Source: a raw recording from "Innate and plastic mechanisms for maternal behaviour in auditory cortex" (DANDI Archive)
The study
Mouse pups away from the nest emit ultrasonic distress calls, and virgin females can learn to retrieve them while co-housed with a mother and litter. The authors imaged calcium in excitatory or inhibitory neurons of the auditory cortex of female mice while playing tones, recorded pup calls and calls morphed to be faster or slower, to ask how much of the cortex's sensitivity to calls is innate and how experience and oxytocin shape it.

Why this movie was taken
It is one of many recordings, across animals and stages, made to compare responses before, during and after co-housing. This C57BL/6 female was pup-naive, before co-housing. One grey panel shows in vivo two-photon imaging of a calcium indicator (type not recorded) in inhibitory neurons; a cell brightens as calcium rises with firing. Pup calls with changed intervals between syllables were played (the session name includes j8a, listed as a prototypical call), but sound times are not stored. The excerpt is raw frames 1607-1840 of 2020, about 0.26 s apart, 0-59.14 s on the clip's clock. It is a 3-frame running mean (0.8 s), lightly smoothed, with fixed contrast and no motion or bleaching correction, so brief events are blurred and shifts may be movement. Scale is not recorded; orientation may be rotated or mirrored. The clip was not chosen for its content and may be uneventful.

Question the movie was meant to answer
Does the brightness of individual inhibitory neurons change while tempo-morphed pup calls are played to a pup-naive female, and if so, in which cells, when, and how similarly across cells?

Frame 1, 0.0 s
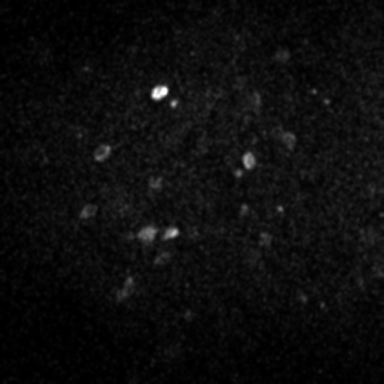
Inhibitory neurons of the auditory cortex release GABA onto neighbouring excitatory cells and onto one another, shaping how strongly, and for how long, the circuit answers each syllable of a pup call. In other work, sound reaches them from the thalamus and from local excitatory neurons; firing opens voltage-gated calcium channels, and the indicator brightens within a fraction of a second and fades over roughly a second. Here the calls' rhythm is altered, which probes whether inhibition in a female without pup experience already depends on call tempo.

The labelled cells are sparse, as expected when a minority cell class carries the indicator. About a dozen somata can be made out, several as rings around a darker centre because the indicator stays mostly in the cytoplasm and out of the nucleus. The small bright dots beside some somata are probably processes cut in cross-section, or the edges of cells lying out of plane. One neuron far outshines the rest, while a neighbouring pair and another compact oval cell are moderately bright and many others are barely above background. This uneven brightness could reflect calcium, indicator expression or depth, so a single frame cannot say which cells are firing; it sets each cell's reference level.

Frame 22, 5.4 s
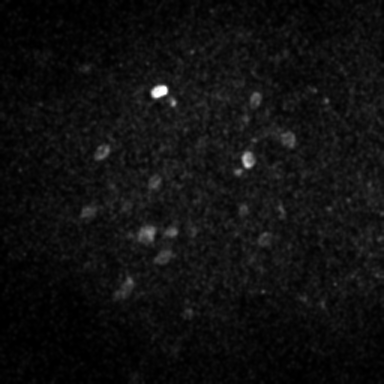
One inhibitory neuron, the smaller member of the neighbouring pair, is probably coming down from a burst of firing that began before this excerpt. It is bright at the start, loses more than half its signal in about 3 s and then stays low, while the larger cell beside it ends where it began. When firing slows, calcium channels close, pumps and exchangers clear calcium from the cytoplasm, and the indicator releases its calcium and dims. At least part of this cell's starting brightness was therefore probably calcium, not just heavy expression.

Only this cell falls and fails to come back. The compact oval cell is far from steady: it rises by about a quarter in the first 1.5 s, drops to about half of that near 3.3 s and regains it by 5.4 s. The brightest neuron and the larger pair member dip with it, less deeply, so the shared part may be a small focus shift; the oval cell's larger swing may include calcium. Only the core of the brightest neuron saturates, so its rim still reports such dips. Without sound times, none of this can be tied to a call.

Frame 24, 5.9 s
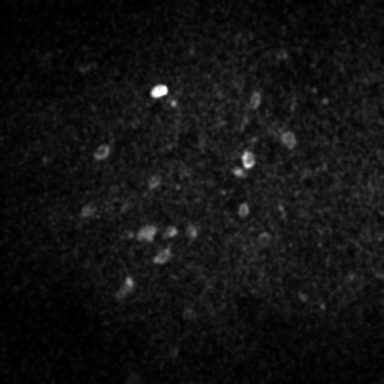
Several inhibitory neurons probably fire together over this half second, and the tissue between them lights up as well. The small cell below the oval neuron and the cell beside the neighbouring pair roughly double or more, the small body touching the oval neuron nearly doubles, and the elongated cell beneath the pair and the ring-shaped cell above the oval neuron rise too. At the same time the diffuse signal between somata climbs from about 5 s, most strongly on the side of the small cell and the elongated cell. With the indicator restricted to inhibitory neurons, that diffuse signal should come mainly from their fine dendrites and axons; in striatum labelled in one interneuron class, such a signal follows the class's collective spiking (PMC6338468).

Movement through the focal plane could also brighten cells, but here the larger somata keep their outlines, the isolated ring-shaped cell across the group hardly changes, and the ring-shaped cell farther below the oval neuron only looks fainter because the tissue around it brightens. A shared input, perhaps a call or a change in arousal, is the likeliest drive; without sound times it cannot be named.

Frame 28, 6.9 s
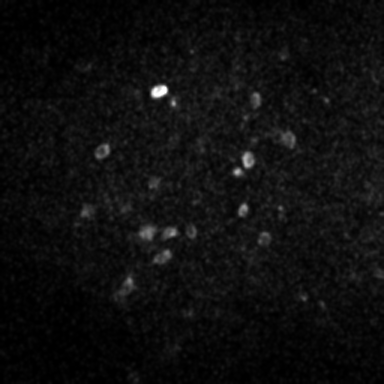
The shared event peaks and the inhibitory neurons now clear calcium at their own rates. The diffuse signal between somata is greatest near 6.1 s, about one and a half times its usual level, and is back to baseline by 6.9 s. The somata follow slightly later: the small cell below the oval neuron reaches about three times its 5.4 s level at 6.4 s, and the body touching the oval neuron, the cell beside the pair and the elongated cell beneath the pair peak with it. By 6.9 s the cell beside the pair has lost about 40% and shows as a thin ring, whereas the small cell and the touching body have lost only about 15%.

A soma that fills more slowly and clears more slowly than the thin processes around it is expected for calcium, because its volume is larger for its membrane. Different decay rates could also reflect how long each cell kept firing or how much indicator it holds. The ring-shaped cell farther below the oval neuron regains contrast as the surrounding signal falls. Slight movement may add to the outline changes, but it does not explain a rise this large that spares the isolated ring-shaped cell.

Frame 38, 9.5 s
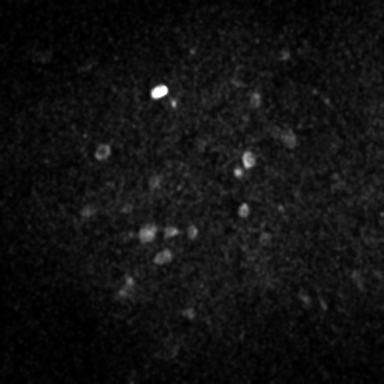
The same inhibitory neurons finish clearing calcium and are then recruited again. The small cell below the oval neuron falls to about a third of its peak by 8.2 s, with a half-decay of about 1.3 s, and the body touching the oval neuron and the cell beside the pair fall with it. Somatic calcium leaves at about this speed after a burst. Tissue does move during the fall: the group shifts sideways between about 7 and 8.5 s, the brightest neuron is briefly pinched and the ring-shaped cell above the oval neuron dips, so part of the decline may be movement.

From about 8.7 s the diffuse signal between somata climbs once more and peaks at 9.5 s, about a third above its usual level and again strongest on the side of the elongated cell. The small cell, the touching body, the cell beside the pair and the elongated cell rise with it, to nearly their earlier peaks. The soma at the lower edge of the labelled group, which hardly joined the first event, now begins to brighten. A repeated shared input, perhaps sound or arousal, best explains this recurrence, because returning to one depth would not light the tissue between the cells so broadly and so briefly.

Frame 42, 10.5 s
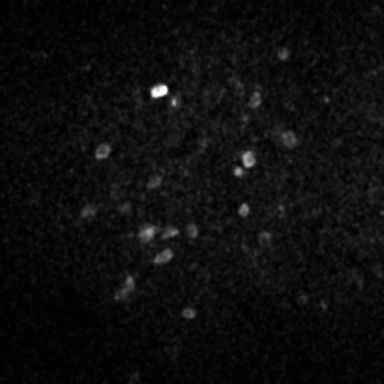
The second shared event ends in the tissue while calcium lingers in the inhibitory somata. The diffuse signal between cells is back to its usual level by 10.5 s. The small cell below the oval neuron, the body touching that neuron and the elongated cell beneath the pair stay near their peaks until about 10 s and have then lost only about 10-15%, so the somata again outlast the processes. The cell beside the pair, which peaked first, has already lost about a fifth.

The soma at the lower edge of the group is the newest recruit: it keeps rising after the tissue signal has turned, to roughly four times its earlier level at 10.0-10.2 s, and is dimming by 10.5 s. The larger member of the pair brightens modestly and falls back. These cells share an onset but differ in how strongly and how long they respond, as expected if one drive reaches inhibitory neurons with different inputs or thresholds. The smaller pair member changes outline without brightening, so slight movement is present, but a burst-like rise and slow fall in several cells is the main event. Whether a call caused it cannot be told.

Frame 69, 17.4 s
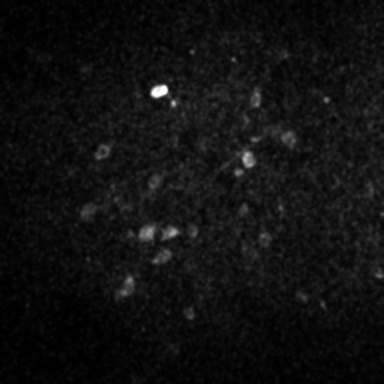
The inhibitory neurons recruited by the second event return to rest. By 11.8 s the small cell below the oval neuron, the cell beside the pair and the body touching the oval neuron have each lost about half of their 10.5 s signal, and the elongated cell beneath the pair and the lower-edge soma have faded too. Neighbouring somata keep their outlines during this fall, and the diffuse signal stays low, so calcium clearance is the most direct reading.

A quieter spell follows. The small cell and the cell beside the pair stay faint, although the lower-edge soma shows a weaker second bump near 12.8 s. This is not a general dimming: near 13.8 s the larger pair member and the brightest neuron are high. From about 16 s the system stirs again. The smaller member of the pair climbs by roughly two thirds between 15.4 and 17.4 s, and from about 17 s the diffuse signal between somata starts a third rise. Thin processes appear around the oval neuron with it, as they would if calcium entered dendrites or axons, although a slightly different plane could also expose them.

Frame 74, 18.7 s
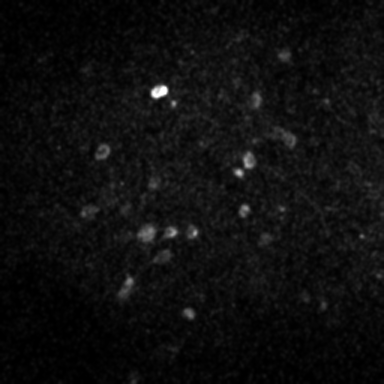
A third shared event recruits the inhibitory neurons. The diffuse signal between somata peaks at 17.9 s, about a third above its usual level and strongest toward the lower edge of the group, and is back to baseline by 18.7 s. The small cell below the oval neuron and the cell beside the pair more than double between 17.4 and 18.2 s, the body touching the oval neuron doubles, and the lower-edge soma keeps rising to twice its starting level. All but the lower-edge soma have levelled or begun to fall by 18.7 s, yet they stay well above rest while the tissue signal has gone, the same order as in the first two events.

The elongated cell beneath the pair, strongly active in those events, stays out of this one, so the membership changes from event to event, as separate inputs to each cell would allow. Some movement accompanies it: the oval neuron's outline changes, its thin processes fade and the smaller pair member becomes more compact. Depth may therefore add to individual rises, but the brief brightening of the tissue itself and the rapid, several-fold rise of the somata favour shared calcium entry.

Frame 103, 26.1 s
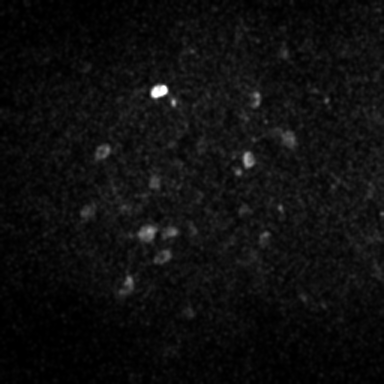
The recruited inhibitory neurons stay active for several seconds after the shared event and then quieten at different times. The small cell below the oval neuron, the touching body and the lower-edge soma hold near or above their 18.7 s levels to about 21.5 s, longer than a single burst would leave the indicator bright, so they probably keep firing. The small cell then halves within about a second, the lower-edge soma fades from 22 s, and the touching body outlasts them, reaching rest only near 25 s. The cell beside the pair fades gradually throughout.

The smaller member of the pair gives one of the clearest bursts here. It climbs by about 60% over its 20.0 s level to a sharp peak at 21.0 s and is back by 22 s, filling a wedge that keeps its shape, while its larger neighbour holds roughly steady. Rise and fall of about half a second each are fast for tissue drift and fit firing followed by calcium clearance. A weak, brief brightening of the tissue near 22.8 s recruits none of these cells obviously. Slow depth change may add to the later fading, but no wholesale redrawing of outlines accompanies it.

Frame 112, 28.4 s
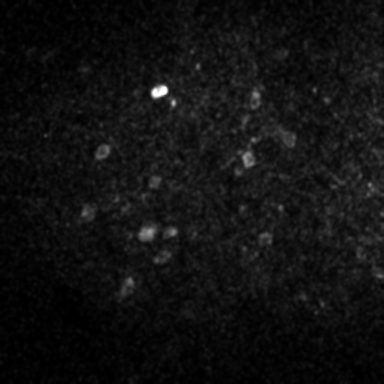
The fine processes of the inhibitory neurons brighten across the tissue, most likely as calcium enters many dendrites and axons at once. The diffuse signal between somata is flat until about 27.9 s and then climbs by about a quarter in half a second, strongest on the oval neuron's far side from the pair, and a thin process appears beside the oval neuron. In mouse visual cortex such signals between cells are coherent over at least 200 µm and respond more reliably than single somata (PMC5519560), so a broad drive can show here before it shows in any cell body.

This time the somata hardly follow. The small cell below the oval neuron, the body touching it and the cell beside the pair all stay at rest, and the pair holds roughly steady. The processes may belong to cells out of the plane, or may be receiving input that does not yet make these cells fire. The oval neuron becomes angular and the brightest neuron is briefly distorted near 27 s, so some movement is present and may help to expose processes; it does not readily explain a brightening that spreads over the whole field while most somata keep their place.

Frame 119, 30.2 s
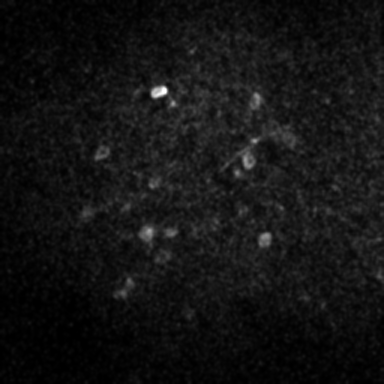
One inhibitory neuron, the ring-shaped cell farther below the oval cell, fires a burst during a double surge of activity in the tissue. The diffuse signal between somata peaks near 28.9 s, dips, and by 30.2 s reaches the highest level so far, more than one and a half times its usual value. The ring-shaped cell is unchanged through the first surge, then doubles between 29.7 and 30.2 s as the second begins. It first brightens as the same ring in the same place, and only afterwards does its centre fill. Calcium enters at this speed, and a rise that begins within an unchanged outline is hard to obtain from depth alone.

The cells recruited by earlier events stay faint, so this surge engages different somata; the uppermost ring-shaped soma brightens modestly. The long fibre beside the oval neuron, probably a dendrite or axon, sharpens with the surge. The plane is changing as well by the end: the oval neuron becomes a rounded ring and the pair dims slightly. A fall of the bright cell over the next second or two would complete the case for calcium.

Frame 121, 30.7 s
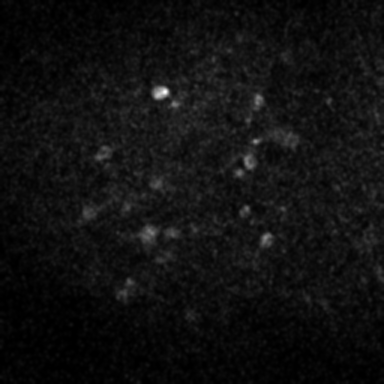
The second surge collapses and the tissue shifts. The diffuse signal between inhibitory somata holds its peak to 30.5 s and then loses about a quarter within a frame, and the long fibre beside the oval neuron fades with it, leaving its bright spot. Calcium clearing from thin processes could be this fast. The ring-shaped cell farther below reaches its maximum at 30.5 s, about three times its resting level, and has already lost nearly a third by 30.7 s, the quick fall expected if its burst has stopped.

Movement is now real and contributes. The whole group shifts sideways, the brightest neuron dims and rounds up, the pair blurs and the small cell below the oval neuron re-emerges as a compact body, so brightness changes in those cells cannot be read simply as firing. A sideways shift also came a second or so after the first two surges. The female may twitch or startle after the cortex is activated; in other work small body twitches occur both spontaneously and in response to tones, and are represented in auditory cortex (PMC13326863). Nothing in the movie shows which came first in the animal.

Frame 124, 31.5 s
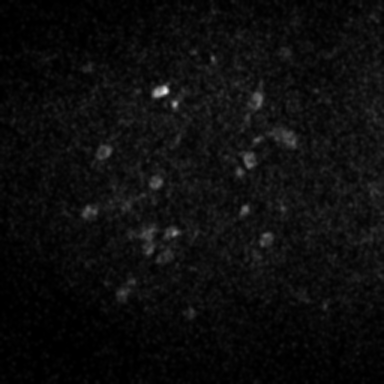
The imaged plane settles at another depth, reshaping several inhibitory neurons in ways that calcium alone could not. The larger member of the pair loses half its signal and breaks up as a separate small body emerges beneath it, the brightest neuron loses about a quarter, and the diffuse signal drops below its usual level. Outlines change more here than at any earlier moment, which makes this a true movement to compare other episodes with.

The ring-shaped cell farther below nevertheless keeps its place and roundish outline while it dims from its 30.5 s peak to half by 31.2 s and most of the way to rest by 31.5 s. Its nucleus reappears as the rim dims. The rise began before the tissue moved and the fall takes about a second, so a burst of firing followed by calcium clearance remains the best reading, with depth possibly hastening the end.

The small cell below the oval neuron is raised while the body touching it and the cell beside the pair stay near rest, so this is not the earlier joint recruitment; with the plane shifting, its rise cannot be assigned to firing.

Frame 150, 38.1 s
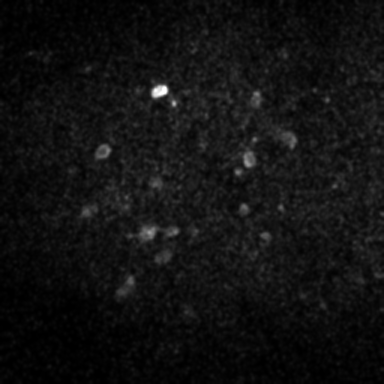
Inhibitory neurons are active one or a few at a time as the tissue settles, until a new field-wide surge starts at the very end. The smaller member of the pair more than doubles from 31.5 s to a peak at 32.5 s, then declines over several seconds. Its larger neighbour recovers over the same second from its dip and then stays subdued, and the small body beneath that neighbour is lost by 33.8 s, so the returning plane contributes. A burst in the smaller cell is plausible but not clean.

Near 34.5 s the small cell below the oval neuron and the body touching it peak together, with the ring-shaped cell above the oval neuron and, weakly, the cell beside the pair. Here the tissue between them stays quiet, so this is either a local shared input or a small change of plane. The ring-shaped cell farther below is nearly steady, apart from slight dips, and does not mirror them.

Between 37.9 and 38.1 s the diffuse signal jumps by about a third, and the larger pair member and the isolated ring-shaped cell across the group brighten with it by nearly half, the ring keeping its outline. That synchrony suggests shared calcium entry, just begun.

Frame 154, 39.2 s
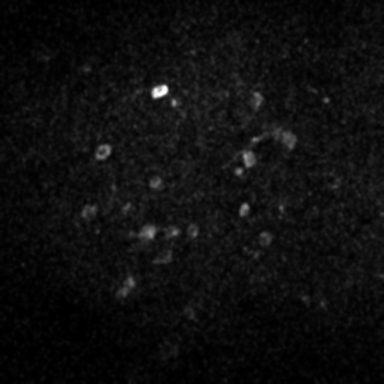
Another shared event passes through the inhibitory network and recruits a neuron that had been quiet until now. The diffuse signal between somata peaks at 38.4 s, about 40% above its usual level and strongest on the side of the brightest neuron and the isolated ring-shaped cell, and is gone by 39.2 s. The isolated ring-shaped cell doubles over its 37.9 s level by 38.7 s and then eases, and throughout it is the same ring around the same dark nucleus. That is the calcium signature sought in this excerpt: brightness changes while the outline stays.

The larger pair member rises and falls with it, and the small cell below the oval neuron climbs by about 70% to 38.9 s, followed by the cell beside the pair, while the smaller pair member does not join. The ring-shaped cell farther below stays near rest.

A curved process, probably a dendrite, joins the bright spot above the oval neuron to the soma beyond it. It outlasts the tissue surge, so a small change of plane probably helps to show it. The tissue surge favours a common drive over depth, and its cause, sound or behaviour, is not visible.

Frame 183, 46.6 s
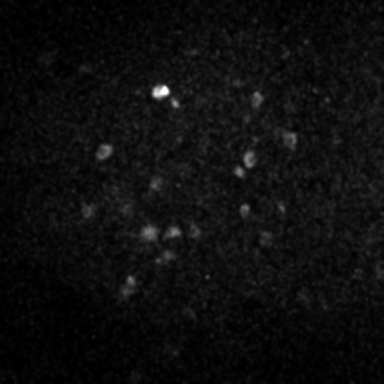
The shared drive strikes again within about 1.5 s, and a different subset of inhibitory neurons follows. The diffuse signal peaks a second time at 39.9 s, about a quarter above its usual level, and the isolated ring-shaped cell and the larger pair member reach their highest levels of the episode at 40.2 s. The ring-shaped cell's nucleus partly fills at this second peak, so a little depth change may add to it, but it is a ring again by 41 s as it dims, at about the speed of calcium clearance. Meanwhile the small cell below the oval neuron, the touching body and the cell beside the pair fall. Inhibition between GABA neurons could produce such opposition, although a sideways shift near 40 s could contribute.

Near 44.7 s those three cells, the elongated cell beneath the pair and, weakly, the ring-shaped cell above the oval neuron brighten together over about half a second and decline over one or two. The tissue between them rises little, so this is a more local event than the surges, perhaps input shared by neighbours. Outlines are not fully stable, and a tilted plane cannot be excluded. No event can be assigned to a call.

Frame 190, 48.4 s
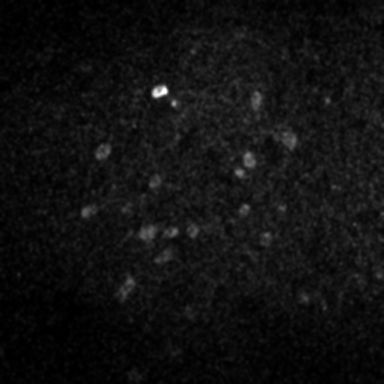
A single inhibitory neuron fires just before the tissue around it surges once more. The ring-shaped cell above the oval neuron climbs by about half from 46.6 s to a peak at 47.9 s and falls back by 48.4 s, remaining a ring in the same place while the oval neuron nearby holds its brightness until it dims slightly at the end. A rise and fall this brief, confined to one soma, fit a short burst and its clearance.

The diffuse signal between somata then begins to climb, by about a quarter between 47.9 and 48.4 s, and fine processes show among the upper somata. As before, calcium in many dendrites and axons is the likeliest source. The cell beside the pair gains about half from its low near 47 s and stays defined, while the small cell below the oval neuron changes little overall, so these two are not recruited as a unit here.

The smaller pair member declines steadily over the interval as its outline shrinks and its larger neighbour turns patchy, which may be clearance, movement or both. Most somata thus do not join the tissue's rise, at least not yet.

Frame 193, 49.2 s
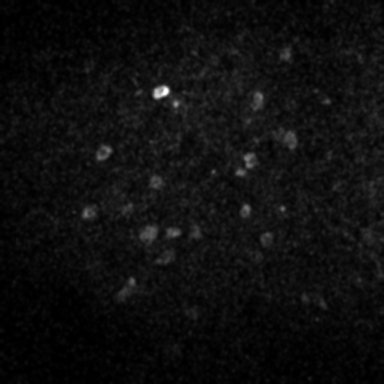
The tissue surge peaks and ends with almost no somatic response. The diffuse signal between inhibitory somata is highest at 48.6 s, about a third above its usual level, and has returned to that level by 49.2 s. A signal that appears and vanishes over about a second across the whole field is most likely calcium in dendrites and axons, here without clear recruitment of the cell bodies in this plane. Either the active cells lie above or below, or the input stayed mostly in processes.

The tissue also shifts sideways near the peak. The ring-shaped cell beside the pair loses its round outline and a third of its signal, the oval neuron becomes notched and the body touching it flattens, so their small changes are better explained by the moving plane. The small cell below the oval neuron gains slightly as it is redrawn, and the pair changes outline with little change in brightness. A shift close to a surge was seen earlier too, so the animal may move when its cortex is activated, but the order here is too tight to separate.

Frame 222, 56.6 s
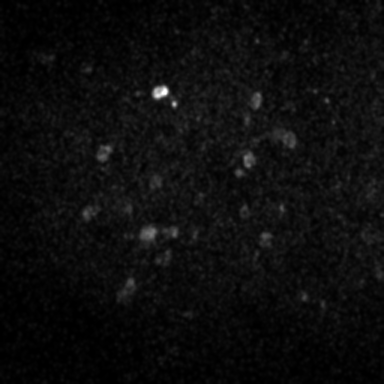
A local group of inhibitory neurons becomes active together after the tissue has moved and settled. Around 50 s the diffuse signal, the brightest neuron and the larger pair member all dip and a body shows beneath the pair, much as near 31.5 s, so the plane truly shifted. By 51.7 s the cell beside the pair has more than doubled, and the small cell below the oval neuron and the body touching that neuron are raised with it. Most of this is lost by about 53 s, as calcium clearance after a short burst would allow.

The ring-shaped cell farther below the oval neuron stays level throughout, and the isolated ring-shaped cell keeps its shape and brightness. The tissue between the cells hardly rises, so this resembles the local joint brightening near 34.5 and 44.7 s rather than a field-wide surge. Outlines nearby are still changing as the plane returns, so shared firing and depth cannot be fully separated.

The larger pair member then recovers unevenly to a compact soma by 56.6 s while the smaller one dims and shrinks. Side processes appear beside it from 52.7 s, so a returning plane is likelier than sustained firing. The recurring cells are quiet by the end.

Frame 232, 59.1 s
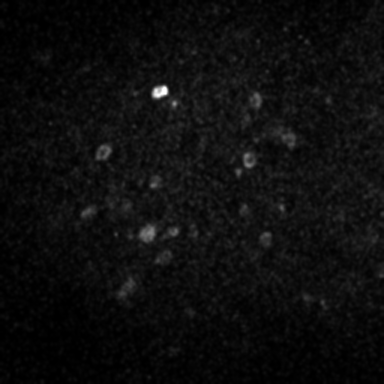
The inhibitory neurons end the excerpt quietly. The diffuse signal sits slightly below its usual level near 57 s and returns without a surge, and the small cell below the oval neuron, the body touching it and the cell beside the pair all stay near rest. The visible changes are mostly of outline: the isolated ring-shaped cell goes from a notched body to a clean ring by 57.3 s with little change in brightness, the oval neuron blurs and then opens into its own ring by 58.4 s, and the larger pair member spreads before regaining a compact soma. Here a shifting plane is the better explanation.

Over the whole excerpt, individual neurons do change brightness in ways that suit calcium. Eight clear surges in the tissue between somata, each lasting about a second, were joined by different subsets of cells: the small cell and its partners in the first three, the ring-shaped cell farther below at 30.5 s, the isolated ring-shaped cell at 38.7 and 40.2 s. Real depth shifts also occur, chiefly near 31 and 50 s. Whether calls drove any surge in this pup-naive female stays unresolved without sound times.

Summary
Inhibitory neurons of auditory cortex release GABA to limit and time the circuit's answer to sound. Firing lets calcium into the soma and brightens the indicator, and pumps then clear it over about a second. In this excerpt the tissue between the sparse labelled cells surges at about 6.1, 9.5, 17.9, 28.9, 30.2, 38.4, 39.9 and 48.6 s, each time for about a second and to roughly 1.3-1.6 times its usual level. This is most likely calcium in the cells' dendrites and axons. Different somata join: the small cell below the oval neuron, the body touching it and the cell beside the pair in the first three surges, the ring-shaped cell farther below at 30.5 s, and the isolated ring-shaped cell at 38.7 and 40.2 s. Somata peak slightly later than the tissue and fall more slowly. Some cells also brighten without a surge, such as the pair's smaller member at 21.0 s. The plane truly shifts near 31 and 50 s, and smaller movements add to other changes. By 59.1 s the network is quiet.

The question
Yes for brightness changes, no for calls. Individual neurons change, not all alike. The clearest are the small cell below the oval neuron, about three-fold at 6.4 and 9.7 s, the ring-shaped cell farther below, about three-fold at 30.5 s, the isolated ring-shaped cell, about two-fold at 38.7 s, and the pair's smaller member at 21.0 s; they begin without the outline changes that a depth shift brings. The small cell, the touching body and the cell beside the pair follow one another closely (correlation about 0.8), including near 34.5, 44.7 and 51.7 s when the tissue is quiet; depth may contribute there. Most other pairs are far less alike, and the ring-shaped cell farther below is flat outside its one burst rather than opposed to the set. Without sound times no surge can be assigned to a call or tempo, so the movie does not show whether these naive neurons respond to tempo. The intervals between surges vary, from about 1.3 to 11 s, so they give no secure sound schedule either.

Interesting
First, the surges change place. The first three are strongest on the side of the elongated cell and the lower-edge soma, and the later ones toward the brightest neuron and the upper somata, with different cells recruited. Different inputs, such as different calls or different behaviour, could do this. Confidence is moderate; sound times would test it.

Second, sideways shifts of the tissue tend to follow the surges, by about 1.5 s. The female may twitch after her cortex is activated, and in other work small twitches occur both spontaneously and in response to tones (PMC13326863). The link is modest, and some shifts come without a surge. Face, pupil and running video aligned to sound times would test it.

Third, two recordings made under the same conditions, one from this mouse and one from another female, also show brief, irregular brightening of the tissue, so it is not peculiar to this minute. In striatum labelled in one interneuron class, such a signal reports collective spiking (PMC6338468). A calcium-independent second label imaged at the same time would exclude movement and blood-volume changes.

Fourth, a process arches from the soma above the oval neuron around a dark area, seen as a straight fibre at 30.2 s and a curve at 39.2 s. The dark area could be a blood vessel with an inhibitory dendrite or axon along it. Confidence is low; a vascular dye would test it.

